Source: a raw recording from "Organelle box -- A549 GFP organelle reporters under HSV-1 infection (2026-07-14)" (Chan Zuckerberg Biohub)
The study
Live human lung adenocarcinoma cells (A549), each well carrying one GFP-tagged organelle marker, are filmed uninfected or after adding mCherry-tagged herpes simplex virus 1 at MOI 3, on a spinning-disk confocal.

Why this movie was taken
It is one uninfected control field (well B6) among 17 control and 32 infected fields with this marker; it was not chosen for what it shows. Top left: GFP-tagged ATP1B3, a plasma membrane marker, as a maximum projection that may not span the cells' whole depth. Top right: label-free phase, reconstructed from brightfield, one plane. Bottom left: the virus's mCherry channel, which would fill infected cells, one plane; no virus was added here. Bottom right: Hoechst (DNA), one plane. Seven frames, 3 h apart, 0 to 18 h after virus was added to the infected wells; 0.351 µm per pixel. Cells can move, divide or detach unseen between frames. Fluorescence is shown at fixed contrast with gamma 0.7, and the brightest parts can saturate. Bleaching, drift and focus are uncorrected.

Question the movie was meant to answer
Without virus, what do the ATP1B3 signal, the nuclei and the cell layer look like over 18 h, as a baseline for the infected wells?

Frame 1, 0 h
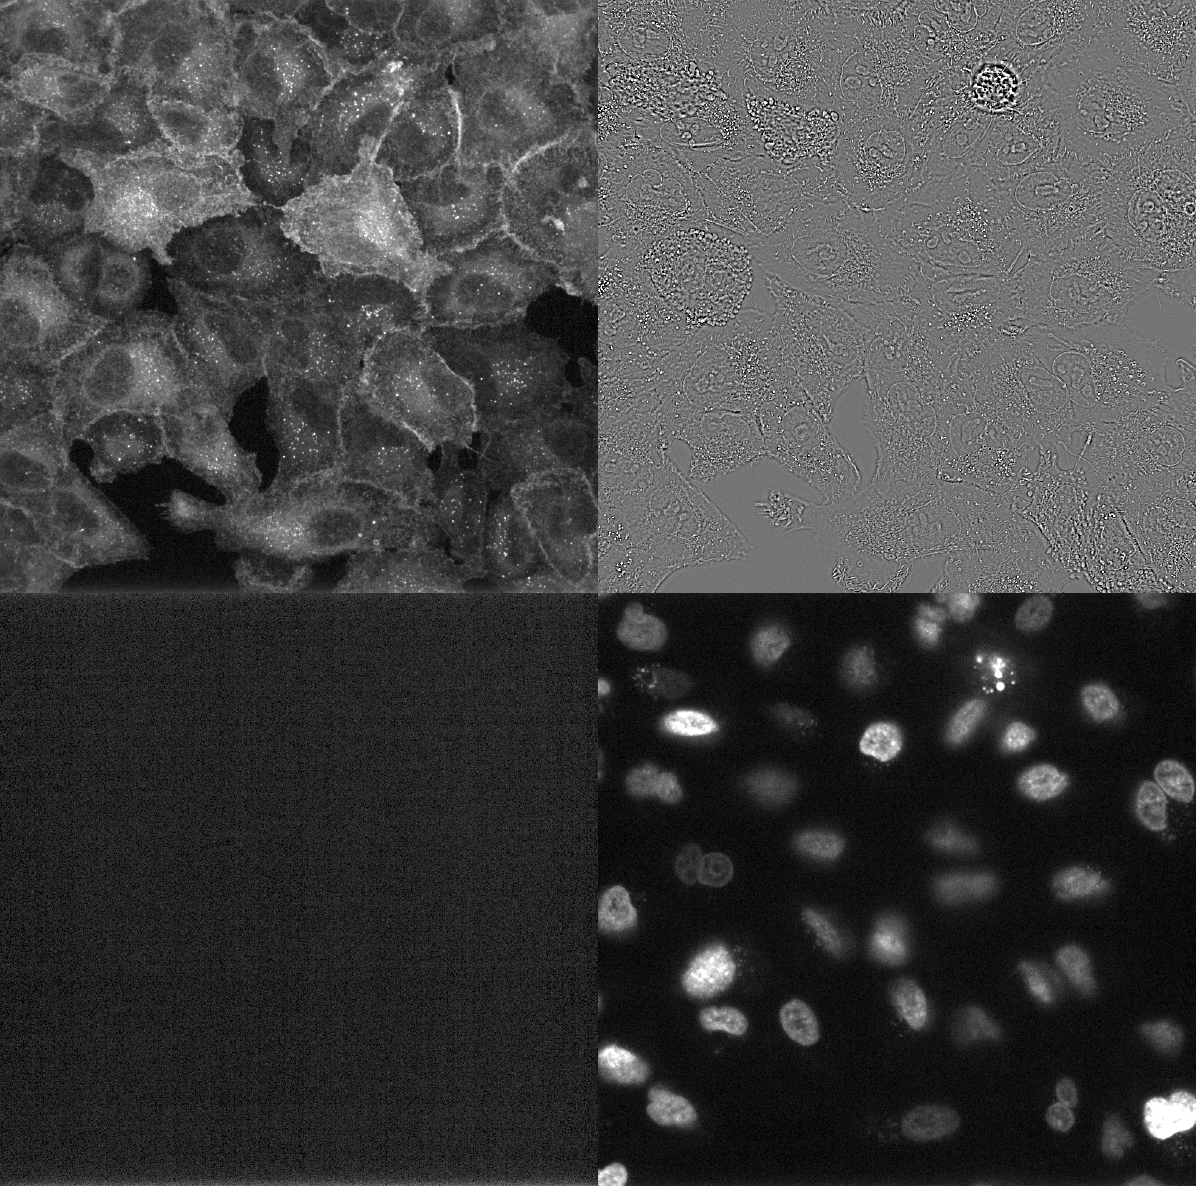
These A549 cells are lung epithelial tumour cells growing as an attached sheet. ATP1B3 is the β3 subunit of the Na⁺/K⁺-ATPase. In other work, β subunits help the catalytic α subunit fold, leave the ER and reach the plasma membrane, where the pump exports sodium and imports potassium. HSV-1 remodels nuclei, membranes and adhesion, so this virus-free field tests what the sheet does by itself over 18 h.

The sheet is now nearly confluent, with cell-free gaps that edge cells could spread into. ATP1B3 outlines many cell borders and ruffled free margins and covers the cell surfaces more diffusely. Its bright puncta are probably endosomes, lysosomes or secretory carriers, which this marker alone cannot tell apart. Neighbours differ widely in signal, so expression of the tagged protein probably varies from cell to cell.

Most nuclei are oval with textured chromatin, as in interphase; because they sit at different heights, brightness in one plane is a poor guide to DNA content. One rounded, phase-dense cell has DNA broken into compact beads, consistent with apoptosis and so with some background death without virus. A large round, granular cell holds two dim, ring-edged nuclei, suggesting binucleation. The mCherry channel shows no cells, as expected.

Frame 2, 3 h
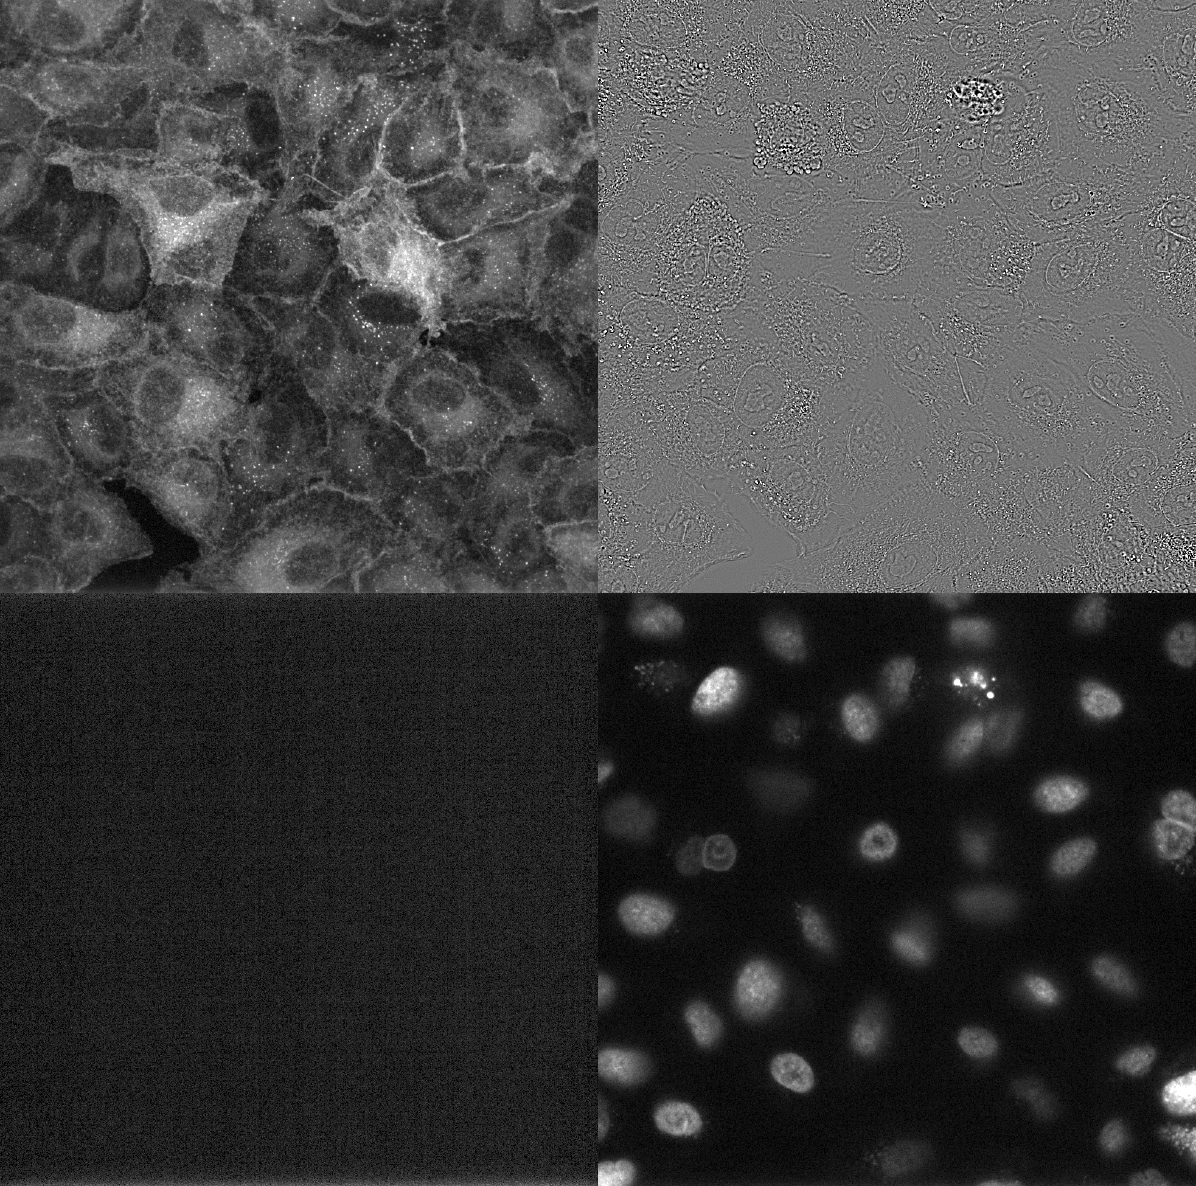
The sheet is closing its own gaps by spreading and migration. The gaps at the right edge and centre are now covered by thin, ATP1B3-positive cells, and the lower-left one has narrowed to a cleft. In other epithelia, cells do this with actin-driven lamellipodia at free margins. Division is probably not needed: no mitotic figure is visible, although one could pass within 3 h.

Contacts between cells keep rearranging: the brightest ATP1B3 cell has narrowed, leaving thin processes and concentrating signal in its body, probably through retraction and thickening rather than new synthesis. Marker remains at borders and in puncta elsewhere.

The apoptotic cell persists as a more irregular, phase-dense remnant with beaded DNA, abutting a live neighbour; engulfment is possible but unresolved. The granular binucleate cell has become less round but keeps both dim nuclei. Other nuclei remain mostly oval and interphase-like, and the mCherry channel still shows no cells.

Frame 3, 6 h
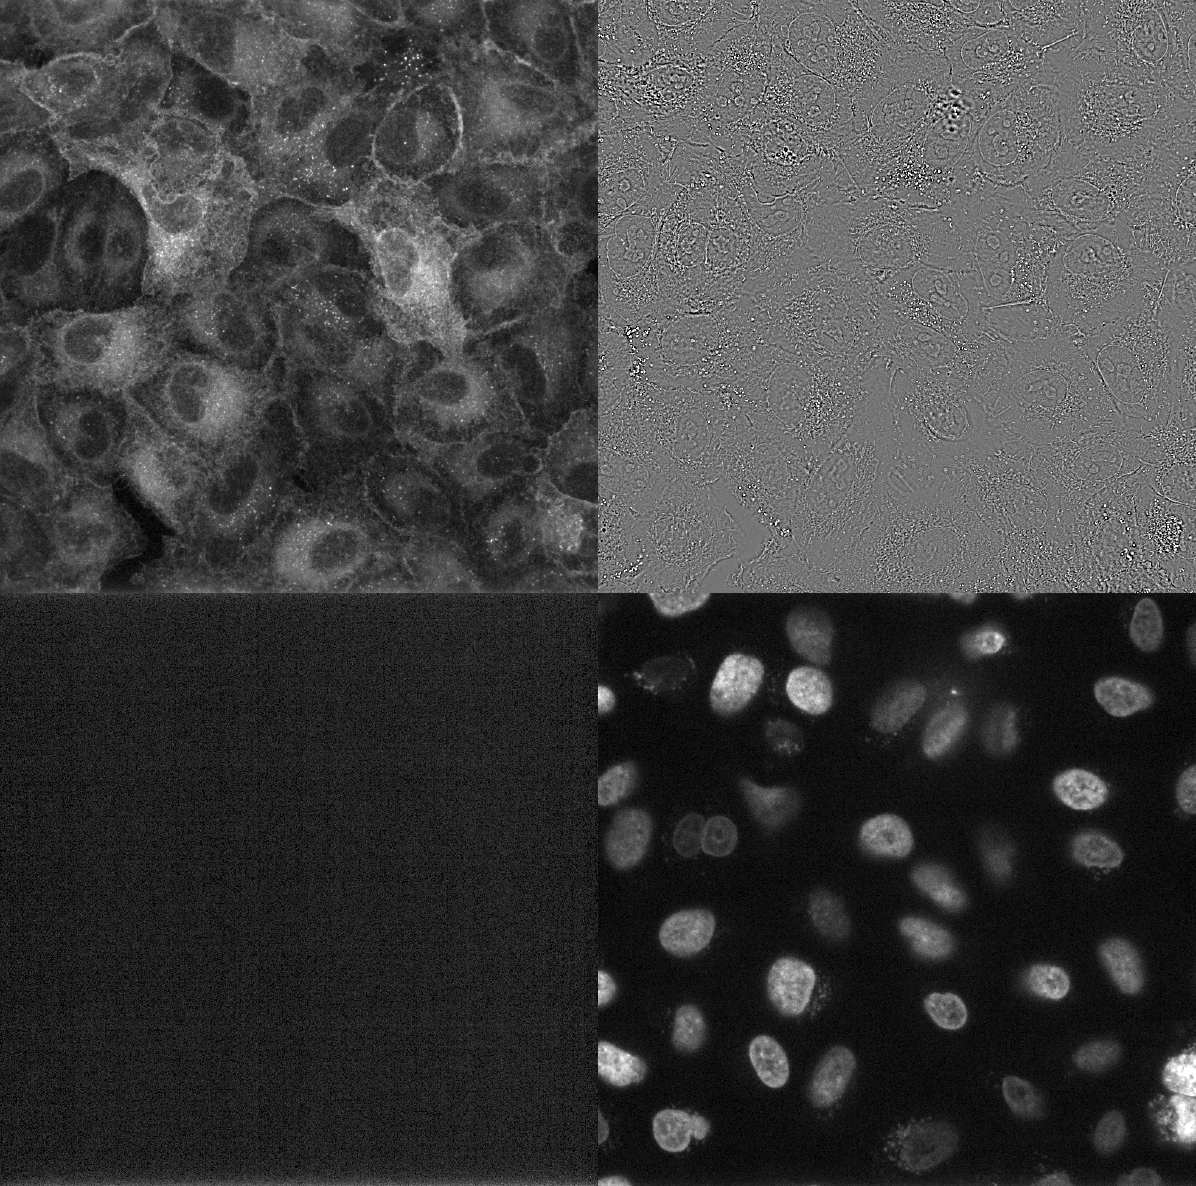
The sheet is still sealing and clearing a dead cell. The lower-left cleft has shrunk from about 430 to 240 µm², consistent with continued spreading. The apoptotic remnant has shrunk to a small phase-dense cluster beside live neighbours, and its many DNA beads are down to one clear spot. Engulfment and digestion or shedding into the medium would both fit, and remaining beads could lie outside the single Hoechst plane.

ATP1B3 remains at borders and in puncta, but its bright lines at margins and contacts stand out less than at 0 h, probably because fewer ruffled free edges remain as the gaps fill. Its perinuclear signal, probably ER–Golgi or endosomal protein, is still about 1.4 times that over the nuclei, as at 0 h, so nothing shows that this pool has grown. Many nuclei look sharper and larger, but focus may explain this, so real swelling is doubtful.

The binucleate cell has spread and keeps both dim nuclei, pressed together with no ATP1B3 border resolved between them. That favours stable binucleation over recent mitosis, although two tightly joined cells are not excluded. One lower-left nucleus now has a side lobe, possibly a bleb or micronucleus. Small Hoechst puncta beside several nuclei are of uncertain origin, perhaps lysosomal dye or cytoplasmic DNA. No mitotic figure or mCherry-positive cell is visible.

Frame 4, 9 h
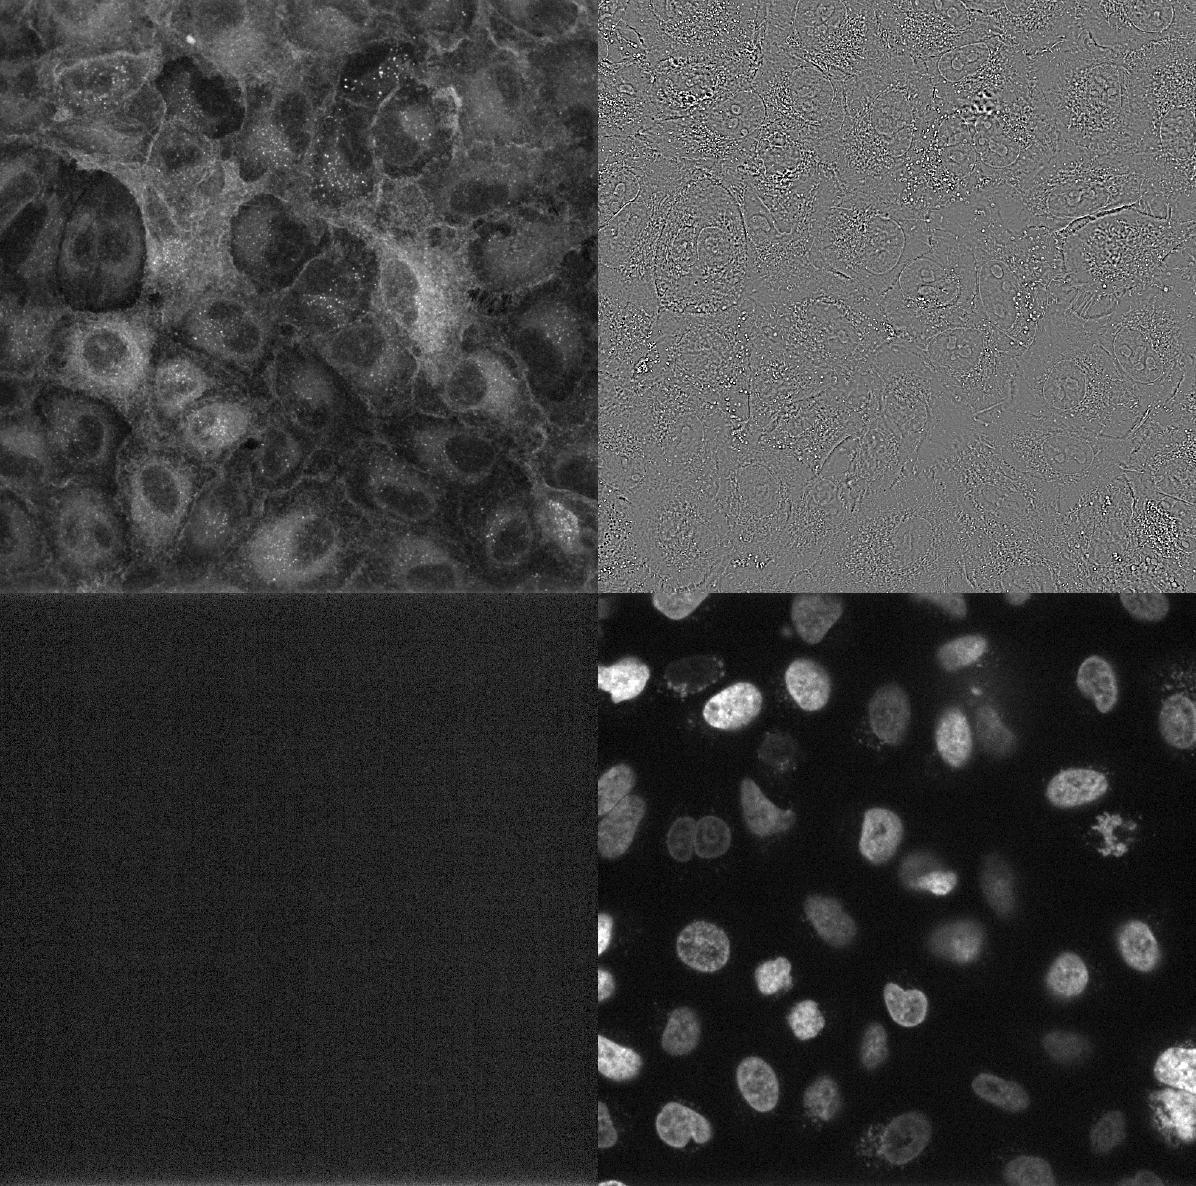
The sheet is now dividing as well as spreading. Two small, lumpy, compact nuclei lie where one large interphase nucleus lay at 6 h, and two small ATP1B3-bright cells enclose them. They are probably daughters, with chromatin only beginning to decondense after mitosis. Near the right edge, another cell's nucleus has given way to a tangle of condensed chromosomes without a smooth nuclear outline, fitting prometaphase. Its ATP1B3-positive margin has fine fibres, perhaps retraction fibres as it pulls in. A rounder nucleus with coarser chromatin at left could be in prophase, but texture alone cannot settle this.

The lower-left cleft has closed, so neighbours now cover that gap. The dead-cell remnant remains as a small phase-dense cluster with faint DNA. The binucleate cell is stable, and the lower-left nucleus still has its broad side lobe, favouring nuclear lobulation over a separate micronucleus. Without mCherry signal, these divisions and nuclear shape changes belong to the uninfected baseline.

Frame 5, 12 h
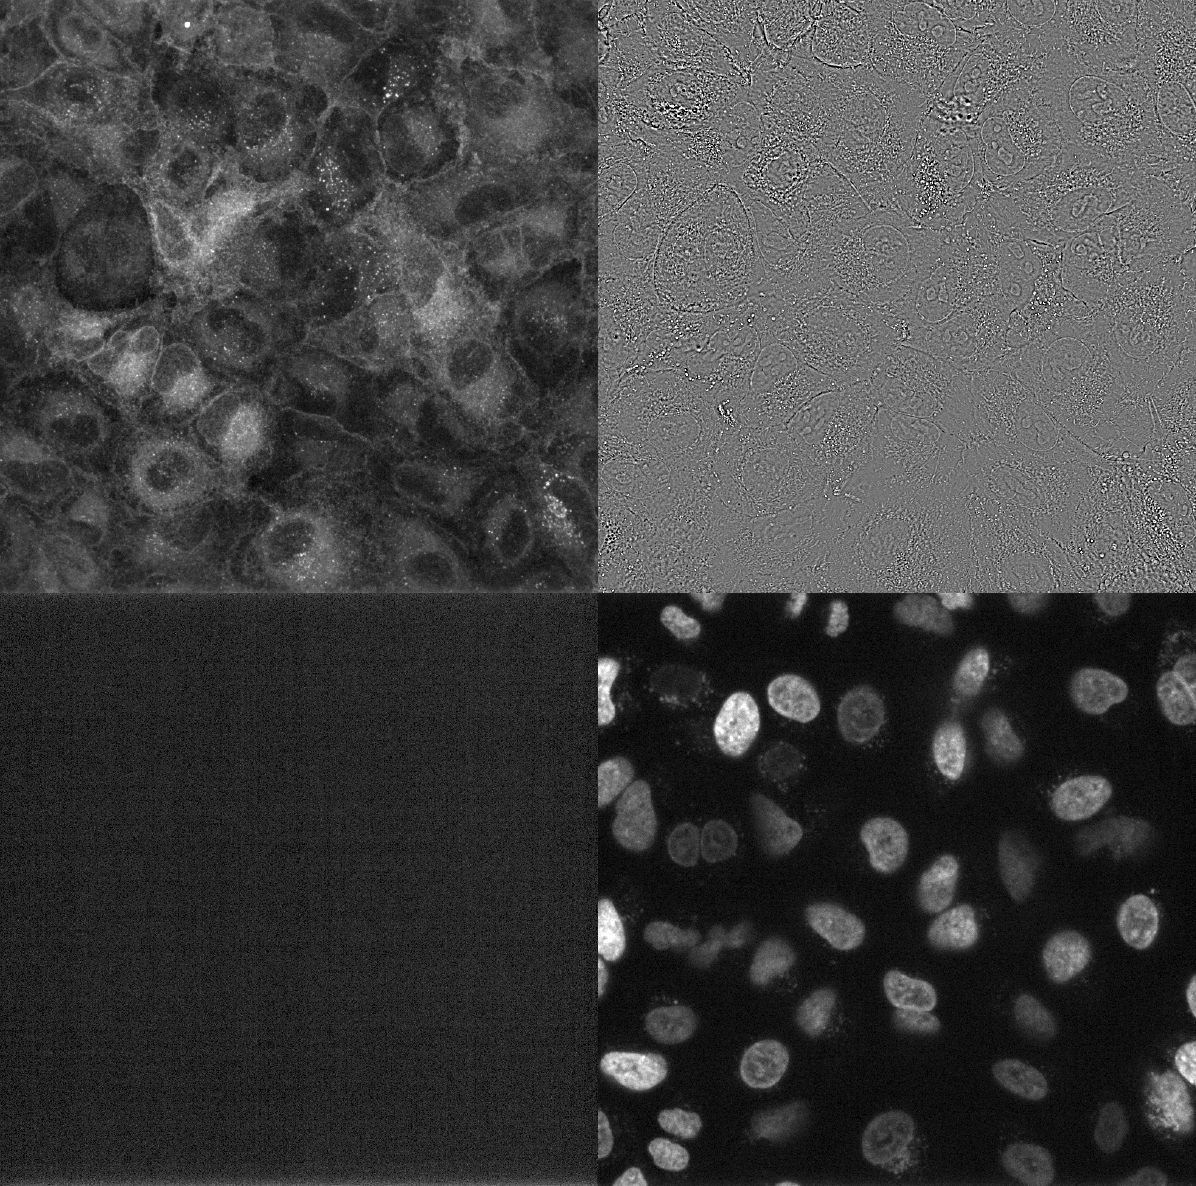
The sheet is now in a run of divisions, and daughters from 9 h are returning to interphase. The two lumpy daughter nuclei have enlarged and smoothed, as expected when chromatin decondenses and nuclear import resumes, and their ATP1B3-bright cells have moved apart. The coarse-chromatin nucleus at left has been replaced by irregular, lobed DNA within two small bright cells, which supports the prophase guess. The lobing may be ordinary early nuclear reassembly or reflect a segregation error.

Near the top, two small compact nuclei replace one large one, probably another division; a compact, lumpy nucleus in a small round cell at upper left may be a daughter of a further one. The side-lobed nucleus at lower left has also given way to two similar small nuclei, so division now seems likelier than stable lobulation.

The prometaphase cell has lost its condensed tangle and left mitosis. Its DNA is dim, elongated and out of plane, but two straight ATP1B3 lines, matched in phase, now cross it between nucleus-like areas. They are probably new membranes of an ongoing cytokinesis, though the number of daughters is unresolved.

The binucleate cell keeps both nuclei. The dead cell's phase-dense cluster persists, but its DNA spot is no longer distinct. There is still no mCherry signal.

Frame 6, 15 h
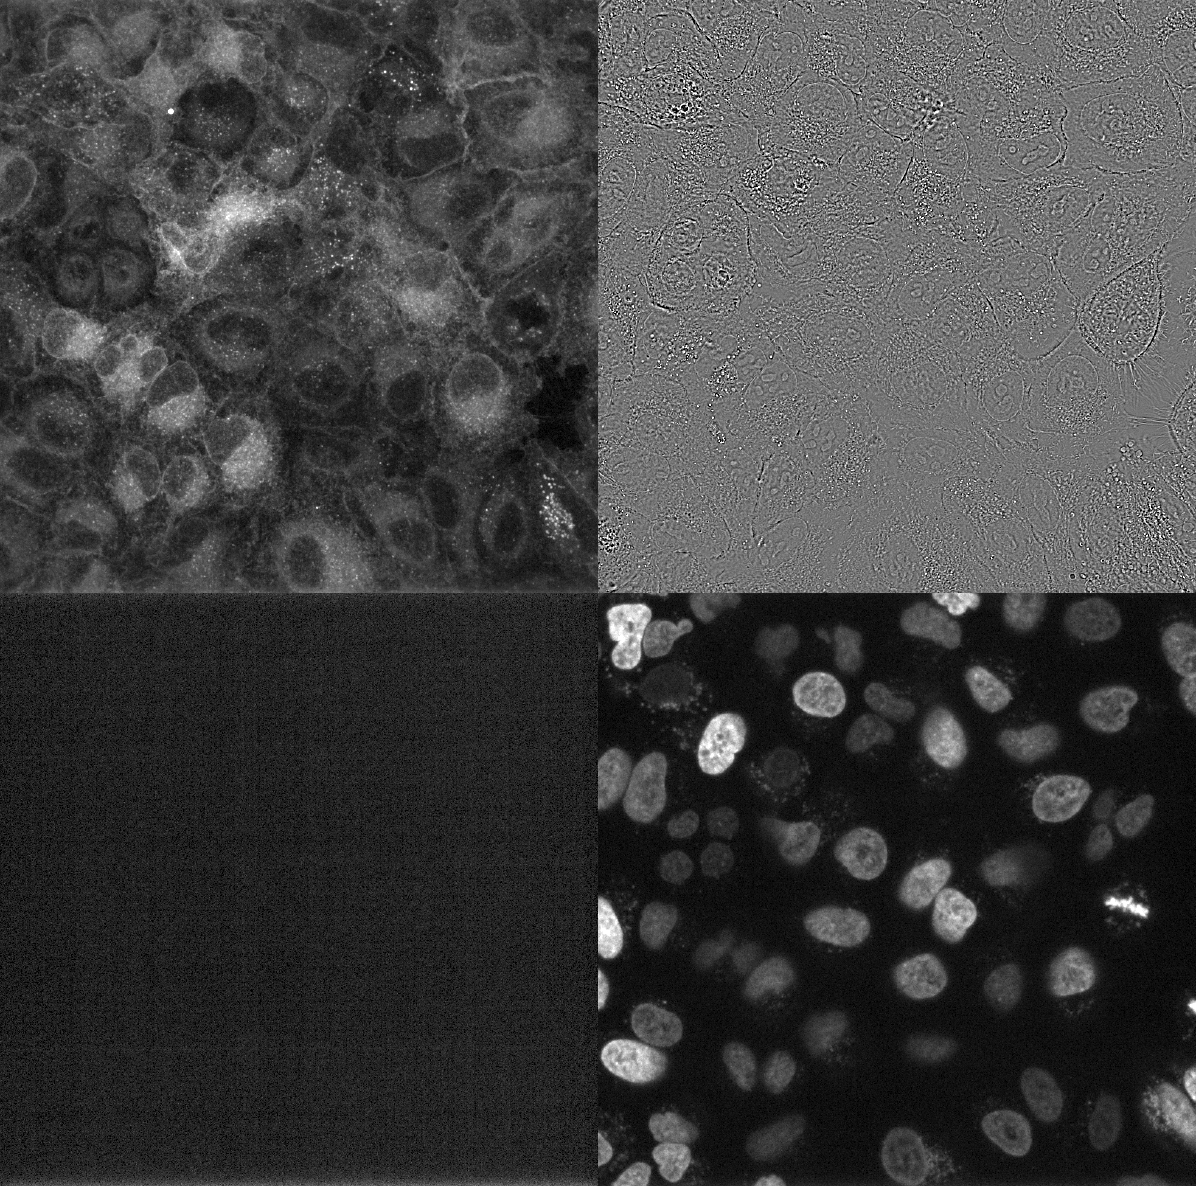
The sheet is still proliferating, and several divisions look abnormal. Four small, dim nuclei occupy the position of the binucleate cell, where there were two at 12 h, and together hold about as much Hoechst signal as the two did. Both nuclei therefore probably went through mitosis between frames. Nuclei sharing cytoplasm usually enter mitosis together, and separate or multipolar spindles could yield four; fragmentation is less likely given their similar sizes. ATP1B3 forms a separate halo around each, with a line between the lower pair, so how far the cytoplasm has divided is unclear.

The former prometaphase cell now holds three nuclei in one ATP1B3-bright cytoplasm, and the lines that crossed it at 12 h are gone. A multipolar mitosis, a cleavage that regressed, or both would fit. Of the two lobed daughters at left, one has a single oval nucleus but the other still has several lobes, favouring a segregation error.

At right, a cell holds a compact metaphase plate. It has pulled in, and an ATP1B3-free gap of about 350 µm² has opened beside it. In phase, fine retraction fibres reach into the gap from this cell and from a second one at the edge, whose chromatin is condensed, so mitotic rounding of both probably reopened the sheet.

One nucleus at lower left and one near the top have become close pairs, probably daughters. The compact nucleus at upper left now probably carries a necked bud, which without mCherry belongs to the uninfected baseline.

